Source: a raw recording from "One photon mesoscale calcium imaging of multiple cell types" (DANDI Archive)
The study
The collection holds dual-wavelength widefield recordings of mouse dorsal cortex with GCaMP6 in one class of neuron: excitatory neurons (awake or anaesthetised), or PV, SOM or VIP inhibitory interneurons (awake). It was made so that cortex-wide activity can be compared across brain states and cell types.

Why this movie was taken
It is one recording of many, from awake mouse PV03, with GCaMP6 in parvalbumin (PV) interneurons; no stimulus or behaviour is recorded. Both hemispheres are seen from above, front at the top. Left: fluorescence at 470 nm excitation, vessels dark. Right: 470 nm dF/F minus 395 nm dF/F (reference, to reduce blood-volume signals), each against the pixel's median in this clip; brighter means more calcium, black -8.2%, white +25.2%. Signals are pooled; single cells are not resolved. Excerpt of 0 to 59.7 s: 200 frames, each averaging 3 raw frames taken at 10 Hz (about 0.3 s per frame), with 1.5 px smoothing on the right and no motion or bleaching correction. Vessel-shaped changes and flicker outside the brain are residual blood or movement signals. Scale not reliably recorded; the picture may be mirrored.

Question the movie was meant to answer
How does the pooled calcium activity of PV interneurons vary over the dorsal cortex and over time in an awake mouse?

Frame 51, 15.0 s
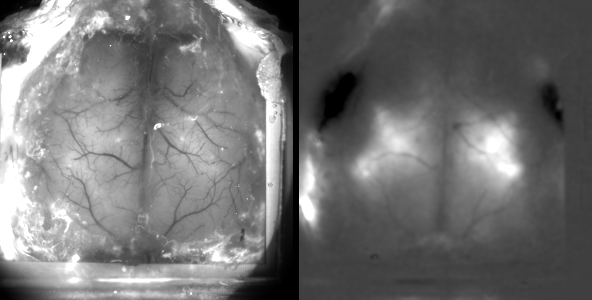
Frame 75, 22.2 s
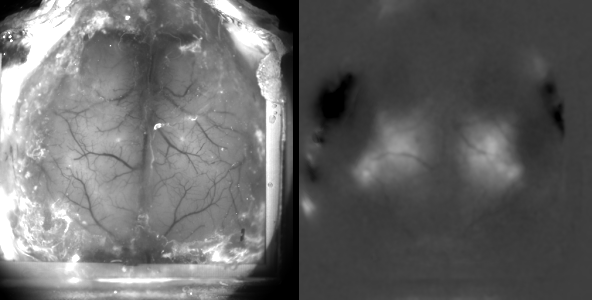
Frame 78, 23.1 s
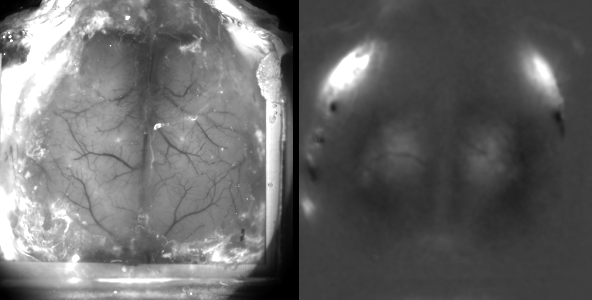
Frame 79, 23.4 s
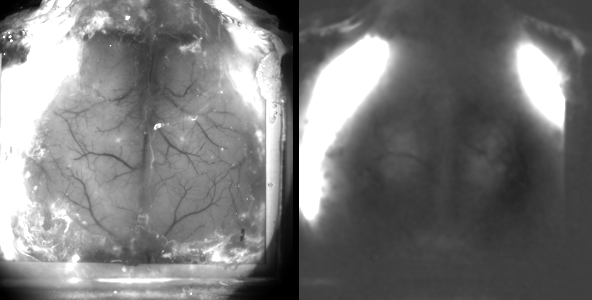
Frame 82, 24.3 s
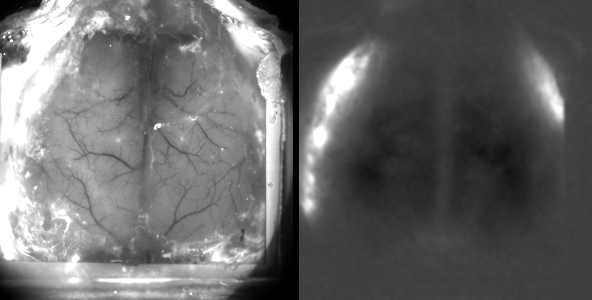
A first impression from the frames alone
Faint fixture features appear mainly during central PV bouts: a possible hidden movement record. Seen: outside the brain, a dark horizontal streak on the bar behind the skull and a small dark spot at the posterior edge appear in bout frames (11.7, 13.5, 15.0, 15.3, 18.6, 51.0 and 52.5 s; streak again at 57.0 s). They are absent or very weak in the displayed low-state frames (27.0 to 47.7 s). Inference: unlabelled hardware cannot report calcium, and scattered fluorescence should brighten it, so darkening next to high-contrast edges suggests tiny displacements during bouts. The animal may therefore be moving its body during the central bouts, which the recording otherwise cannot show. The notes guessed movement as the drive without any internal evidence. This would also set how much vessel-edge signal in bouts is motion.

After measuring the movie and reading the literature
Tiny head-frame shake marks sustained central PV bouts
In two of three awake mice with labelled PV inhibitory cells, the head and its metal bar shook by a small fraction of a pixel during long bright episodes in the middle of the cortex (three such episodes in all), so these movies probably contain a hidden but incomplete record of body movement.

What could not be tested comes first: there is no body video, and no raw 10 Hz or separate 395 nm frames, so the animal's movement is inferred.

The reader proposed that a dark streak on the bar and a spot at the wound edge reveal hidden movement during central PV bouts. Both marks exist, but the streak is a poor gauge. It turns bright as well as dark in bouts, is uncorrelated with central PV (-0.04), and displacement explains 8% of its variance. It lies beside saturated glare in a subtraction of two wavelengths, which may shape it.

The underlying idea survives direct measurement. In the left panel the bar, wound edge and anterior skull move together. Frame-to-frame bar displacement is 0.032 px in bouts and 0.006 px in quiet, and two thirds of bout frames but no quiet frame pass threshold. All 3 PV onsets in the movie (2 bouts, one of which dips and resumes) have jitter in the same 0.3 s frame. A second estimator agrees. Adding the movie's own cortical glow to a motionless bar gives at most 0.0054 px of jitter, though it can fake up to about a third of the slow vertical offset. Three-frame averaging limits timing and can hide fast movement, but cannot create bout-locked jitter.

The shake does not create the calcium signal: the bout increase is 15.6% with or without rigid correction. Expected motion error is about 0.2% in typical cortex and 0.6% at strong edges.

Several results limit the claim. Jitter does not scale with PV within bouts. A small central peak at 29.1 s had no threshold jitter. In PV02, the 1 sustained bout is accompanied by jitter, but cortex was already rising before threshold was crossed. PV05 shakes throughout with no link to PV (0 of 6 peaks). Excitatory SLC11 is weaker (3 of 5 peaks), VIP13 borderline (6 of 11), and anaesthetised SLC03 shows a small correlation (0.16). Thus 3 of 3 sustained bouts in two of three PV mice support it.

Anterolateral PV peaks outside the central state had no threshold jitter (0 of 13 in PV03 and PV02); because they were chosen outside that state, this shows only that such events can occur without shake. Limb or trunk identity is inference.

Movement-linked cortical activity is well known (PMC9687960), and rigid registration is routine (PMC10764905). The record reports no behaviour; the likely source paper was unreadable. What is left is practical: a partial movement flag, and a warning that state comparisons in such recordings may be confounded by movement.

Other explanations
(1) Stray or scattered cortical light mimics displacement: about 3% for the jitter. Tested by adding the movie's own cortical map, frame by frame, as a halo on a motionless bar with the measured mean brightening: jitter in bouts is 0.0054 px at most (measured 0.032), 0 bout frames exceed threshold for any of 3 halo widths. For it: a steep halo gives a false slow y offset of -0.025 px (measured -0.078 px), so up to about a third of the slow offset could be light.
(2) Motion creates the PV signal: under 1%. Median cortical gradient 1.96%/px (95th percentile 6.78%/px) times 0.085 px is about 0.2% to 0.6%, against about 15%.
(3) Rig or table vibration unrelated to the animal: about 10%. For: PV05 shakes continuously without a cortical link. Against: onset and stop with 3 of 3 sustained bouts in PV03 and PV02. Only 3 bouts, so coincidence is not fully excluded.
(4) Arousal or startle drives both PV and posture: not excluded, overlaps the main explanation.
(5) The streak as a direct displacement read-out: not supported (8% of variance). Glare, tilt, defocus, or movement between the two exposures may dominate; untested.

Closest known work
Nearest opened: PMC9687960 (passages read), a review stating that locomotion activates much of the cerebral cortex and raises somatosensory firing. Same: movement-linked cortical activity. Differs: locomotion is measured directly; the passages read do not describe PV widefield or fixture displacement.
PMC5946730 (passages read): two-photon V1; locomotion suppresses most superficial Pvalb cells and increases deeper ones. Differs: single cells in V1, treadmill.
PMC10764905 (passages read): widefield Ca frames rigidly registered and parameters saved. Differs: used for correction; the passages read do not use them as a behaviour record.
PMC11116703 (passages read): warns that unmonitored movement activity can be misattributed.
PMC10570354 (passages read): reference-channel correction of widefield motion artefacts.
PMC6768091 and PMC5723385 could not be opened.
What is left as new: only the use of unlabelled hardware displacement to flag movement in this dataset, counted in 3 sustained PV bouts of two mice.

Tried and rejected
Streak darkness as a movement or PV measure: rejected (r -0.04, R2 from shift 0.08). Lead or lag: flat peak at 0 to +1 frame, unresolved. Graded coupling within bouts: none (r -0.16, 0.25; jitter against PV change -0.06, -0.11). Right side bar: poorer x agreement (0.43-0.52). Lateral flash at 23.4 s: a false spike in the anterior estimate, with no bar movement (0.002 px), not pursued. Central vessel region: y shift correlates the other way with PV (+0.27), so shifts estimated over active cortex are unreliable and were not used. First phase-correlation script failed, replaced by phase slope.
Processing: the left panel is rotated, shrunk from 512 to 300 px, averaged over 3 frames and cut to 8 bits. Averaging can hide fast jitter and limits timing to 0.3 s but cannot by itself make jitter appear only in bouts; rounding plus stray light was simulated and gave at most 0.0054 px. The right panel's wavelength subtraction and damping of saturated pixels could shape the streak and spot. The 60 s excerpt limits the bout count.

